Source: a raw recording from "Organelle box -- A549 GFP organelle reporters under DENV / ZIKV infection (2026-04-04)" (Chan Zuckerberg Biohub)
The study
The archive collects live 3D imaging of A549 human lung adenocarcinoma cells. Each well carries one GFP-tagged organelle marker (LAMP1, GOLGA2, NCLN, EDC4, PNPLA2, RPL36 or PEX3) and is uninfected, Dengue-infected or Zika-infected. With RPL36 there is one well per condition and nine fields per well; fields of one well may overlap and are not independent replicates.

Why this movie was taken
It is one uninfected control field (well C4), for comparison with Dengue (C5) and Zika (C6) fields shown with the same layout and fixed contrast. It was not selected for any event. Left panel: GFP-tagged RPL36, a ribosome marker, as a maximum projection that may not span the cells' whole depth; gamma 0.7, and the brightest parts can saturate. Right panel: label-free phase of the same field, one plane, reconstructed from brightfield. Spinning-disk confocal, 0.352 µm per pixel. There are only five frames, at 0, 6, 12, 18 and 24 h after the first; cells can move, divide or detach unseen between them. Filming began a few hours after virus was added to the infected wells. Bleaching, drift and focus are uncorrected.

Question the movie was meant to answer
In uninfected cells, how is the RPL36 signal distributed, and do it, the cells' shape or their number change over 24 h?

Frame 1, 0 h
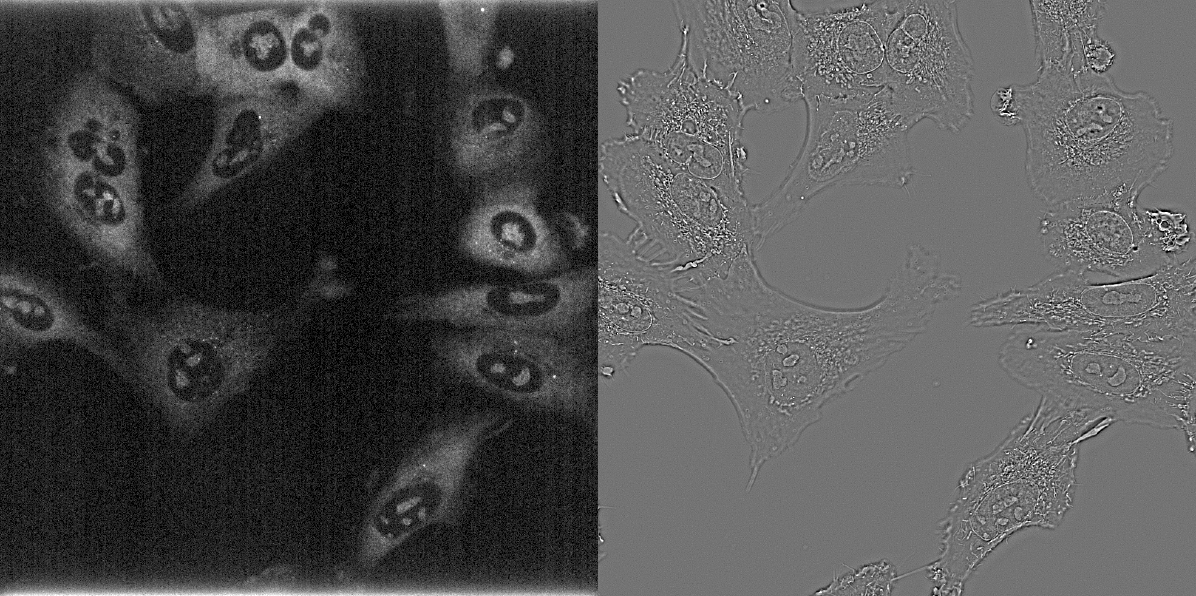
These A549 lung adenocarcinoma cells carry GFP on RPL36, a protein of the large (60S) ribosomal subunit, so the marker follows both the making of ribosomes and the working pool. From other work, ribosomal proteins are made in the cytoplasm, imported into the nucleus and assembled with rRNA in nucleoli; the pre-60S particles then cross the nucleoplasm and leave through nuclear pores to finish maturing and translate. Dengue and Zika depend on host ribosomes, and this uninfected field shows what the marker, cell shape and cell number do without virus.

The cells now show the pattern expected of active ribosome supply: RPL36 fills the cytoplasm and concentrates in one to several irregular nucleoli, which phase also resolves, while the nucleoplasm between them stays dark, suggesting that few tagged subunits reside there at any moment. That is a steady-state distribution; it does not measure assembly or export rates. Cytoplasmic signal differs between cells, probably through expression level or thickness, since thin lamellae look dim. About a dozen cells, some cut by the field edge, are attached and spread, with open substrate left for migration or growth. One cell region at the left holds lobed or multiple nuclear profiles, and a few small, rounded, refractile bodies beside other cells may be dying cells or fragments.

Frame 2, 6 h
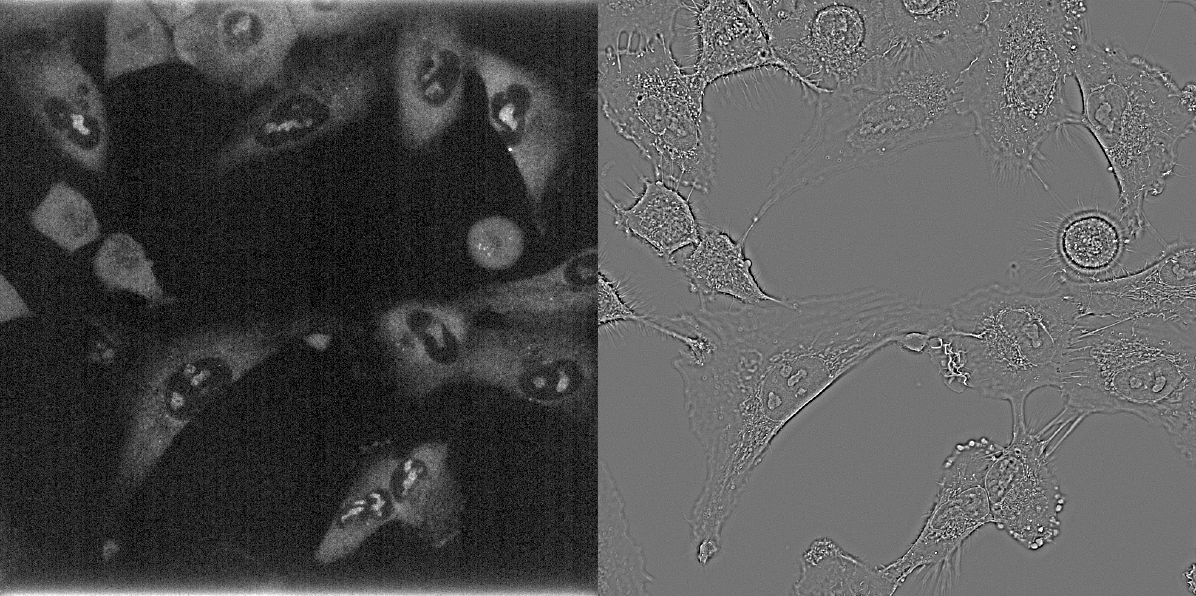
The uninfected cells are cycling, and RPL36 redistributes with division. Near the right-hand group, one cell has rounded to about 20 µm: RPL36 fills it with no nucleolus, apart from a few bright spots and a slightly darker centre where chromosomes probably exclude ribosomes, and phase shows a smooth sphere tethered by fine radial retraction fibres, which favours mitosis over death. A compact cell at the upper edge is probably in metaphase without having rounded fully: it lacks a nucleolus and holds a dark bar about 12 by 4 µm, as expected of a chromosome plate seen edge-on. In other work, rRNA synthesis stops and nucleoli disassemble in mitosis, their contents mixing into the cytoplasm (PMC3347620).

Two compact neighbours on the left also lack nucleoli, each with only a small, faint RPL36-poor patch. They are probably new daughters, although such patches also fit metaphase chromosomes, and thick cytoplasm could hide a nucleus in projection. At the bottom, two adjoining cells occupy the place of one; they are probably daughters too, with nucleoli already rebuilt. None of these divisions was filmed.

Spread interphase cells keep the nucleolar pattern, some with brighter nucleoli, which could reflect focus or cell-to-cell variation. Cells have migrated and reshaped, and the count is modestly higher, though traffic across the edges contributes.

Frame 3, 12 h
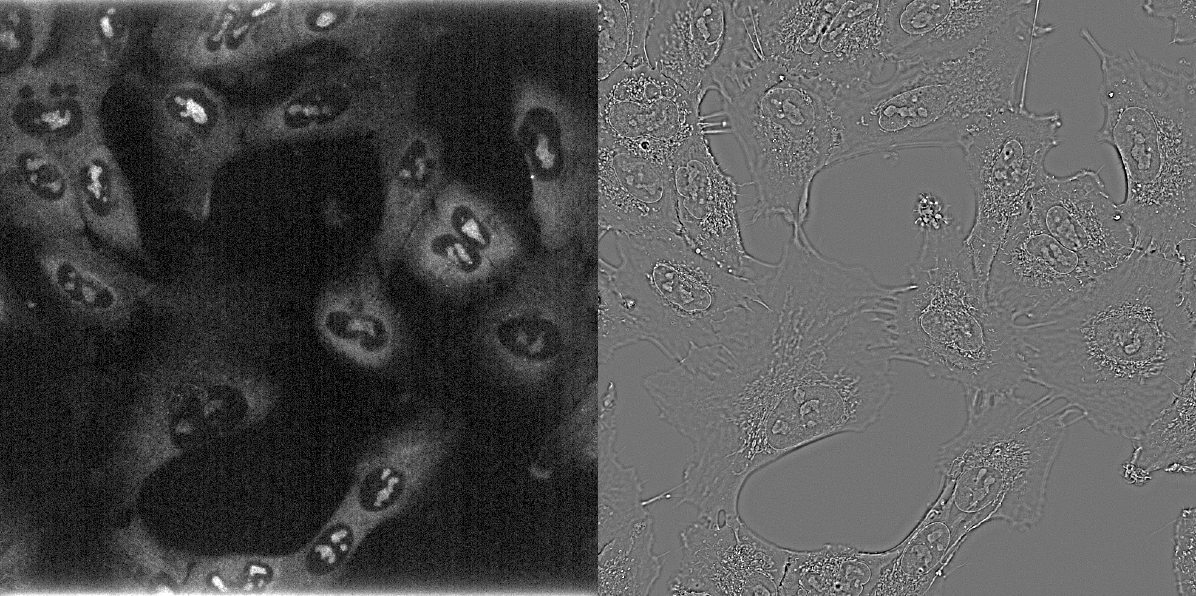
The cell that had rounded for mitosis has probably divided and returned to interphase. Close to its former place, two tightly apposed nuclei now carry bright RPL36 nucleoli in shared-looking or closely abutting cytoplasm. This fits daughters that have restarted rRNA transcription and rebuilt nucleoli, as known from other work, although division was not filmed and a binucleate cell remains possible. At the upper edge, where a compact cell had a likely metaphase plate, no nucleolus-free cell remains; a second close pair of narrow, parallel nuclei with nucleoli lies nearby, but its parent cannot be identified. A granular cluster in a gap has almost no RPL36 signal and is probably debris; its origin is unknown.

On the left, the compact cells without clear nucleoli are gone. Flatter cells with nucleoli occupy that region, consistent with daughters maturing, though migration makes identities uncertain.

The population is more spread, and nuclei number about 22 against about 17, from division and probably edge traffic. Thin neighbours now border bare patches with smooth concave edges, suggesting tension along them. Around nuclei, cytoplasmic RPL36 is little changed on average; the wide, faint areas are mostly lamellae, probably dim because they are thin. This does not show ribosome loss.

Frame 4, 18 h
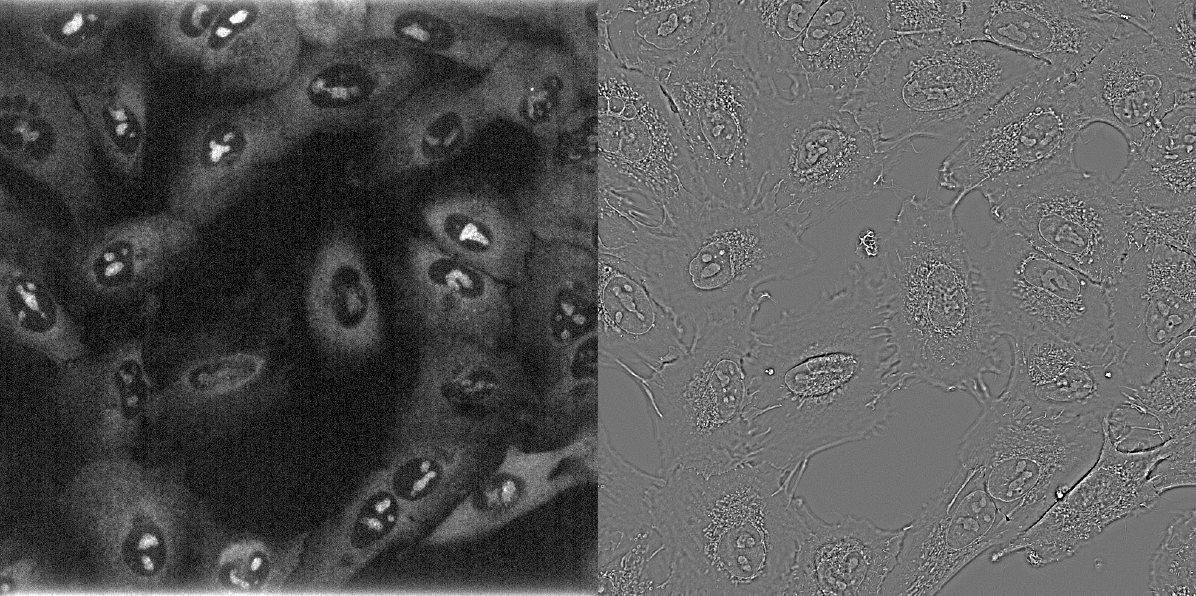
The population keeps growing and closing its gaps while most cells hold the interphase RPL36 pattern. About 27 nuclei are now visible against about 22, from unseen divisions and probably edge traffic, and thin lamellae border smaller bare patches.

The tight pair on the right now looks like two cells: its nuclei have moved apart, and a boundary in phase and a dark seam in RPL36 separate their cytoplasm. This favours daughters over the binucleate cell left open at 12 h. Both keep bright nucleoli.

The cell at the upper left retains small round bodies beside its nucleus that exclude RPL36. Phase gives each a thin, nucleus-like outline, so they may be micronuclei, which often lack nucleoli, but vacuoles would also exclude ribosomes.

Nucleolar brightness still varies. One elongated nucleus below the centre has faint nucleoli, probably because cytoplasm overlies it rather than because ribosome production has slowed: phase shows granular cytoplasm across much of that nucleus, and RPL36 signal veils its interior. At the lower right, a narrow cell with strong cytoplasmic RPL36 and sharp phase edges is probably contracted and thicker, concentrating the ribosomes in projection.

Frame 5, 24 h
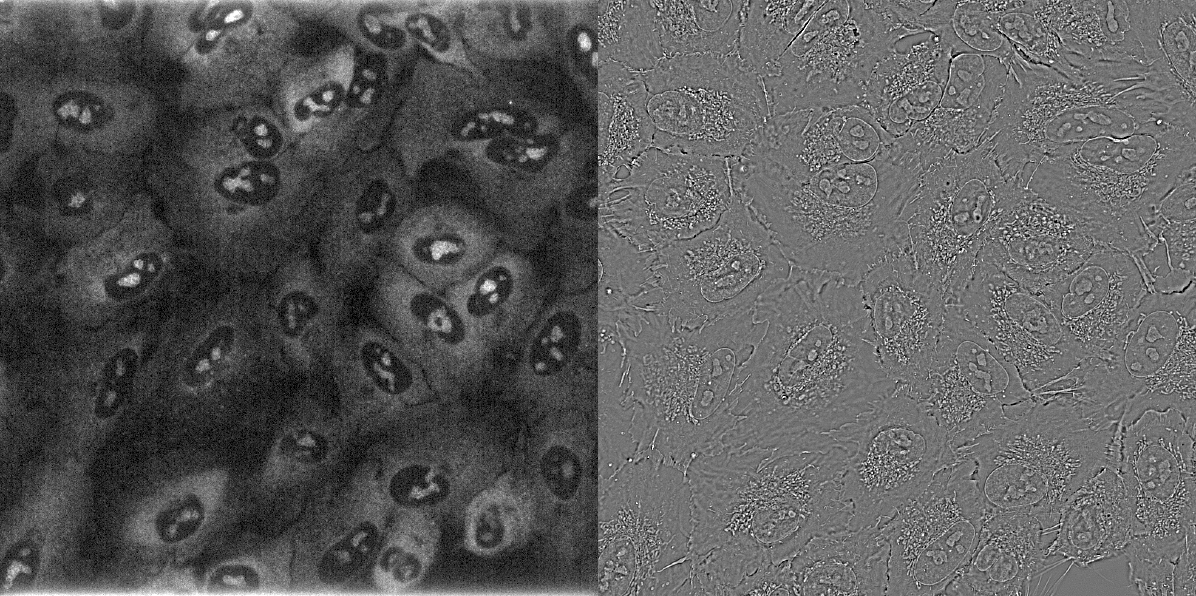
The uninfected cells have grown into a nearly continuous sheet, with about 36 nuclei against roughly 27 at 18 h. Unseen divisions probably contribute, along with edge traffic. Phase shows cell surface across most former bare patches; where RPL36 is dark there, the lamellae are probably just thin.

RPL36 distribution has not changed in kind. Nearly every nucleus keeps nucleoli in a dark nucleoplasm, consistent with continued ribosome production. An elongated nucleus below the centre, probably the one with faint nucleoli at 18 h, now shows them clearly, with the granular cytoplasm lying more to one side, favouring overlying cytoplasm over slowed production.

The likely daughters on the right now adjoin a third cell. In the lower one, the curved nucleolus has probably become a ring with a dark centre, within normal nucleolar variation. Two closely apposed nuclei at the upper right lack a clear boundary, so a binucleate cell, daughters or overlapping neighbours all remain possible. Compact cells at the lower right have bright cytoplasm, probably because they are thicker.

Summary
RPL36 marks the large ribosomal subunit. From other work, it is imported into the nucleus and joins rRNA in nucleoli, and the new subunits then leave to translate in the cytoplasm. At 0 h the cells showed that layout: bright nucleoli, dark nucleoplasm and filled cytoplasm, in spread cells with much open substrate.

At 6 h one cell had rounded up, very probably in mitosis, with RPL36 spread through it and no nucleolus. A second, less rounded cell at the upper edge lacked a nucleolus and held a dark bar, probably a metaphase plate. By 12 h two close nuclei with bright nucleoli lay near the rounded cell's former place, and by 18 h a boundary separated them. This fits division followed by nucleolar rebuilding, although the division itself was not filmed. Two compact cells without clear nucleoli at 6 h were probably young daughters, though still being in mitosis is not excluded.

The cells spread and migrated, and nuclei rose from 13 at 0 h to about 36 at 24 h, while clearly bare substrate fell from about 40% of the field to almost none. Almost all interphase nuclei kept clear nucleoli throughout.

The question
The movie answers this partly. Distribution is clear: interphase RPL36 occupies nucleoli and cytoplasm and leaves the nucleoplasm dark in all five frames. The only clear change in kind is in the cells at 6 h that were probably in or just out of mitosis. Cell shape also changes clearly, from separated, spread or elongated cells (0 and 6 h) to neighbours meeting in a sheet (24 h).

Number rises in every frame, but edge traffic prevents a division rate being read from the counts. RPL36 amount stays unresolved, because thickness, focus and bleaching affect brightness. One field of one well cannot establish the uninfected norm, or any virus effect without the infected fields.

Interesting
1. Nucleoli stand out more at 6–24 h than at 0 h: their median signal peaks at 18 h, nearly double the 0 h value above background, and is lower again at 24 h, while cytoplasm around nuclei changes by only about 15%. Two other fields of this well also have brighter nucleoli at 18 h than at 0 h. Growing cells may be making more ribosomes, or flatter cells may cover their nucleoli less. Confidence in the contrast change is moderate; in its cause, low. Full-depth stacks with 5-ethynyluridine pulse labelling of nascent RNA, with and without low-dose actinomycin D to block Pol I, would separate these.

2. Small round bodies excluding RPL36 sit beside nuclei at the left or upper left at 0, 6, 12 and 18 h, and beside single nuclei elsewhere at 0 and 24 h. Several have a thin, nucleus-like outline in phase. They may be micronuclei from chromosome missegregation, or vacuoles; whether one cell line of descent carries them is unknown. Confidence is low. A DNA dye, lamin B1 staining and frames every few minutes would test this.

3. By 24 h, phase granules gather on one side of many nuclei. They could be lysosomes, lipid droplets or mitochondria near the centrosome, showing cell polarity. The asymmetry is fairly clear; the identity is a guess. Phase imaging with the LAMP1, PNPLA2 and GOLGA2 lines, plus mitochondrial and centrosome labels, would test it.

